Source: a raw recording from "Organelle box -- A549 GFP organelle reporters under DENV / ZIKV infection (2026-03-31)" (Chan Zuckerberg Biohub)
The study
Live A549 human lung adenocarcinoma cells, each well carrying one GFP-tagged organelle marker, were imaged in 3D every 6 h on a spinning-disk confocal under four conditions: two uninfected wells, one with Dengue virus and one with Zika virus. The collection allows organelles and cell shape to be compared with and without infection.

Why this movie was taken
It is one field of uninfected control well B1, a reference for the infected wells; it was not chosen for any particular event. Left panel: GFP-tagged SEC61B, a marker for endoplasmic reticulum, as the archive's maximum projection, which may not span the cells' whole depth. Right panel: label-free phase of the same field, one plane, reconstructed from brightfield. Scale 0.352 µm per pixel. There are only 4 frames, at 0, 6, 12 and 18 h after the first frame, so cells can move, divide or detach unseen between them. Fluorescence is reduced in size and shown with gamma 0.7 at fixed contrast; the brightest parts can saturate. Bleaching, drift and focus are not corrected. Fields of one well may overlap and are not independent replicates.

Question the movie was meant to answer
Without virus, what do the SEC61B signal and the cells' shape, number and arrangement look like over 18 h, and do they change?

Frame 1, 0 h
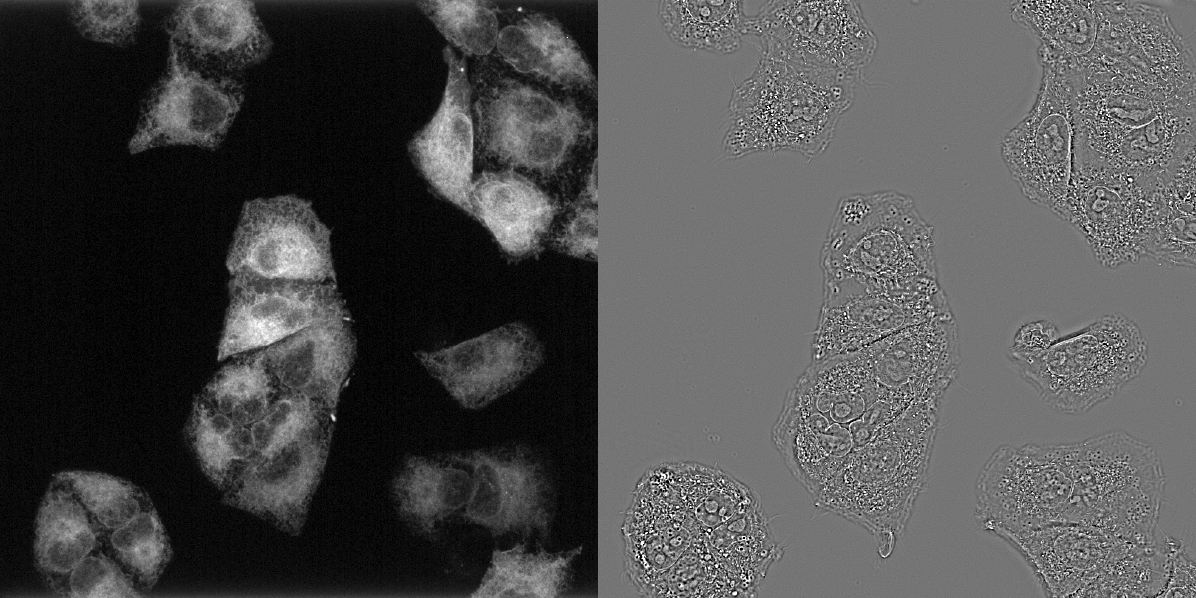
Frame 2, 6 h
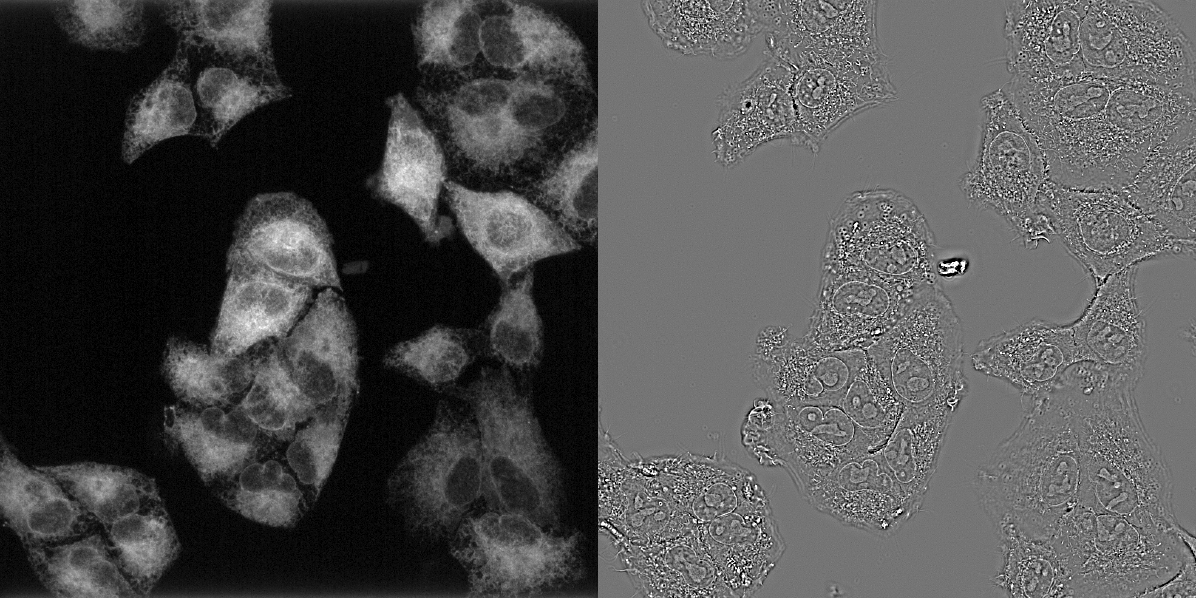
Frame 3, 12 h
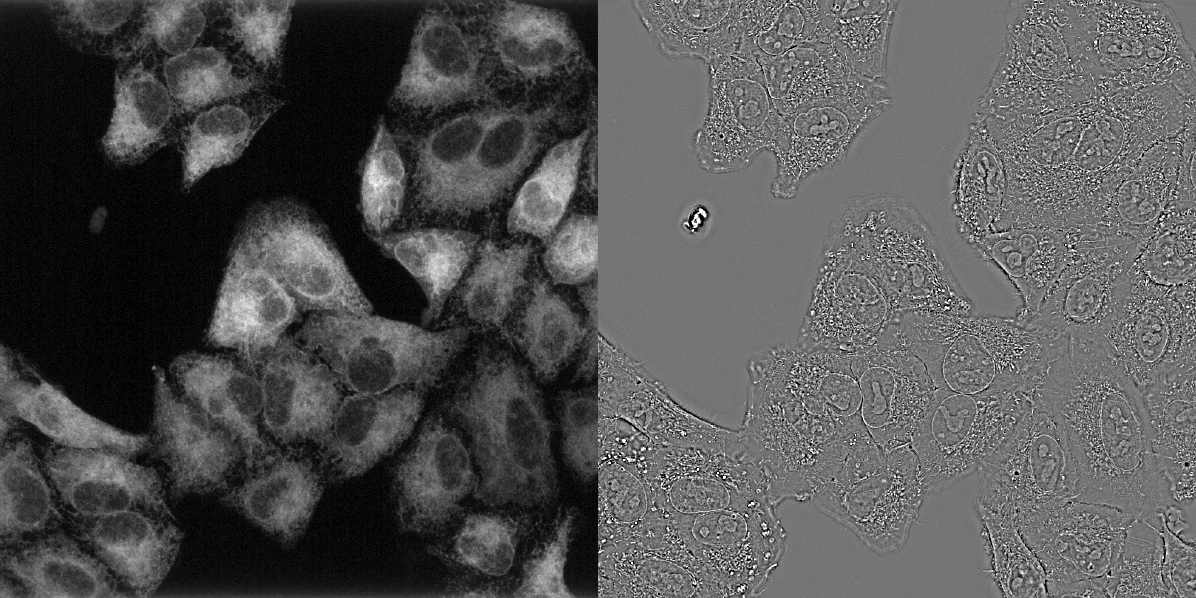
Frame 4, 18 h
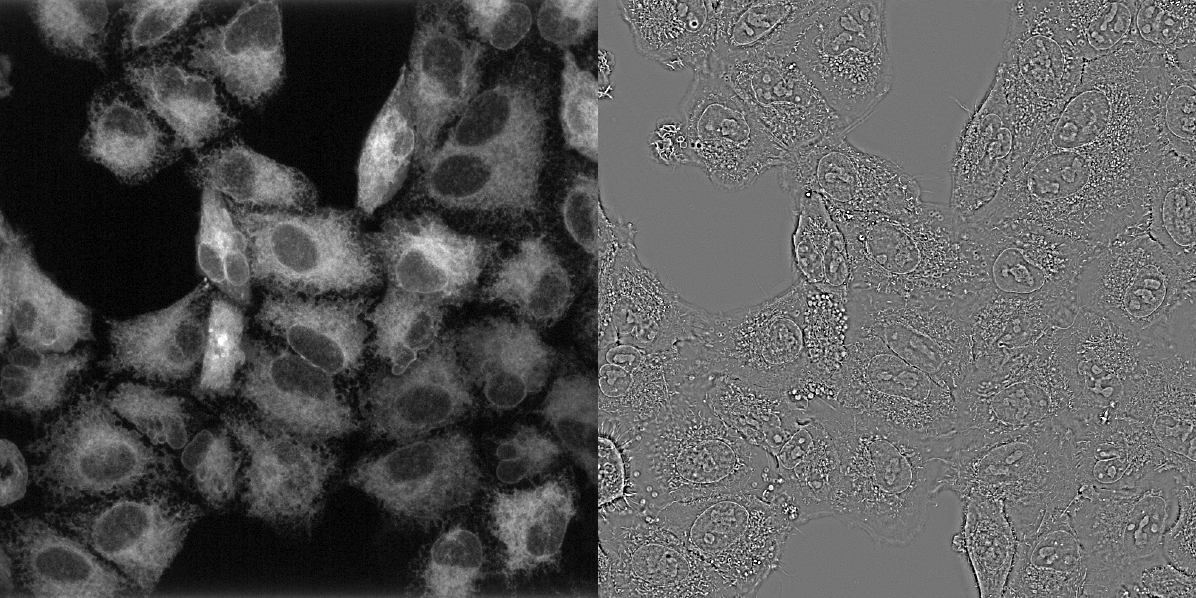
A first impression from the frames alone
Nucleus with a string of small compartments individually rimmed by SEC61B. At 18 h this cell has a small main nucleus and a chain of progressively smaller rimmed bodies running from it toward the cell margin. Separate SEC61B rims suggest membrane enclosure typical of micronuclei or nuclear buds, and the chain arrangement resembles a broken chromatin bridge or nucleus drawn through a constriction. ER-wrapped vacuoles could look the same. The triangular cell near this site at 12 h had a lobed nucleus and is a possible, unproven, predecessor. Rupture-prone micronuclei are known to trigger cytosolic DNA sensing, so spontaneous ones would matter as background in an infection study.

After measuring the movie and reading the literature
Split-looking nucleus, probably ordinary lobing
In one uninfected lung cancer cell the nucleus looks split into one large and two smaller compartments outlined by ER membrane; 19 of 110 uninfected cells scored at 18 h had clearly divided nuclear outlines, so it is probably ordinary nuclear lobing or budding, though DNA was not stained.

What cannot be tested comes first. There is no DNA or lamin signal, no 3D stack and no frame between 12 and 18 h, so neither the content nor the origin of the small compartments is shown. The one content test available failed to discriminate: dark holes in the cytoplasm of another cell reach 32-58 grey, overlapping the target's main nucleus, lobe and bud (43, 49, 54). I had first read the grey level as support for nucleoplasm and withdraw that.

What is seen is one cell at 18 h with a main nucleus, a middle lobe and an end bud, about 91, 44 and 11 µm² by hand outline. The first septum is bright (119 against 50-60). The second is clear on 5 of 7 lines (79-99) and weak at its left side (69, 67). They touch, so this is a divided nuclear outline with two small parts, not a long string, and separate enclosure of the bud is not certain. Phase supports a groove at the main septum but shows no clear nucleolus or outline for lobe or bud.

The GFP is a maximum projection. It could stack a lobe, fold or vacuole beside the nucleus, or fill a vacuole with ER signal from above and below. It would not readily make the groove in the single phase plane. Display scaling and saturation do not explain the rims.

Is the shape rare? At 18 h, 19 of 110 scorable uninfected cells had a clearly divided nuclear outline and 16 more were ambiguous; 6 of 110 had three or more compartments. By field: 7/28, 7/30, 5/23 and 0/29. The last field speaks against a uniform background. At 0 h the main field already had 3 of 18. The count is mine alone, unblinded and approximate; fields may overlap. Infected cells were not counted, so nothing is claimed about virus.

My best reading is ordinary nuclear lobing or budding (about 70%, inferred), ahead of vacuoles or ER folds (12%) and a broken bridge (10%). In another cell of this frame both lobes of a bilobed nucleus contain nucleolus-like bodies, so real nuclear lobes do take this ER-rimmed form here. The proposed 12 h predecessor matches a neighbouring cell better in brightness (171 against 167; target 101).

The nearest paper opened, PMC2851613, followed HeLa cells under drug stress: 99 of 344 buds came from bridges, 98 arose after mitosis without one and 147 by interphase protrusion. Shape alone therefore cannot name the route. Little is left as new. The practical point is that divided nuclear outlines are background in 3 of these 4 uninfected fields.

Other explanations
1. ER-wrapped vacuoles or ER folds (about 12%). For: grey level overlaps that of dark holes in cytoplasm; no nucleolus in lobe or bud; refractile feature at septum. Against: smooth rim continuous with the nuclear outline, and similar rims on lobes that hold nucleolus-like bodies in another cell. 2. Micronuclei or fragments from a broken chromatin bridge (about 10%). For: graded row; bridges are a published source of buds. Against: no bridge, sister or mitosis seen (0 events); compartments in contact; 6 h gaps hide the history. 3. Projection overlap of separate objects (about 5%). For: the GFP is a maximum projection. Against: the phase plane has a groove at the main septum. 4. Constriction (about 3%): no slit seen. The 12 h triangular predecessor is not supported: its perinuclear signal (171 linear) matches the bright single-nucleus cell at 18 h (167), not the target (101); brightness does not prove lineage.

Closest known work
Nearest opened: PMC2851613 (text, figures not seen), HeLa H2B-GFP time-lapse with low-dose hydroxyurea. Micronuclei just after mitosis: 78/212 from bridges, 134/212 from lagging chromatids. Of 344 buds: 99 from bridges, 98 at the end of mitosis without a detectable bridge, 147 by interphase protrusion. Same: nuclear buds and micronuclei. Differs: DNA marker, drug stress, cell line, known history. Left as new: only an SEC61B picture of such a shape in uninfected A549, without proof of content. PMC3206950 (passages): interphase budding, buds on a thin chromatin stalk, lamin B1-negative. PMC4350100 (passages): lobulation after YB-1 knockdown in HeLa. PMC10754076 (passages): flavivirus ER compartments; relevant only to infected fields. PMC13761373 (not opened, abstract): blebs typically form within 12 h after mitosis.

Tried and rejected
Grey level as proof of nucleoplasm: first taken as support using one hole at 22 grey, dropped after three holes inside thicker cytoplasm gave 32-58. Phase nucleoli in lobe and bud: not found. Descent from the 12 h triangular cell: brightness speaks against it. My earlier statement that lobed nuclei are in 5 of 5 movies was by eye; counted at 18 h it is 3 of 4 uninfected fields including the main one, with 0 of 29 in uninfected1_7. Infected rates: not counted, so no comparison is made. Literature rate for A549: not found in titles and openings.

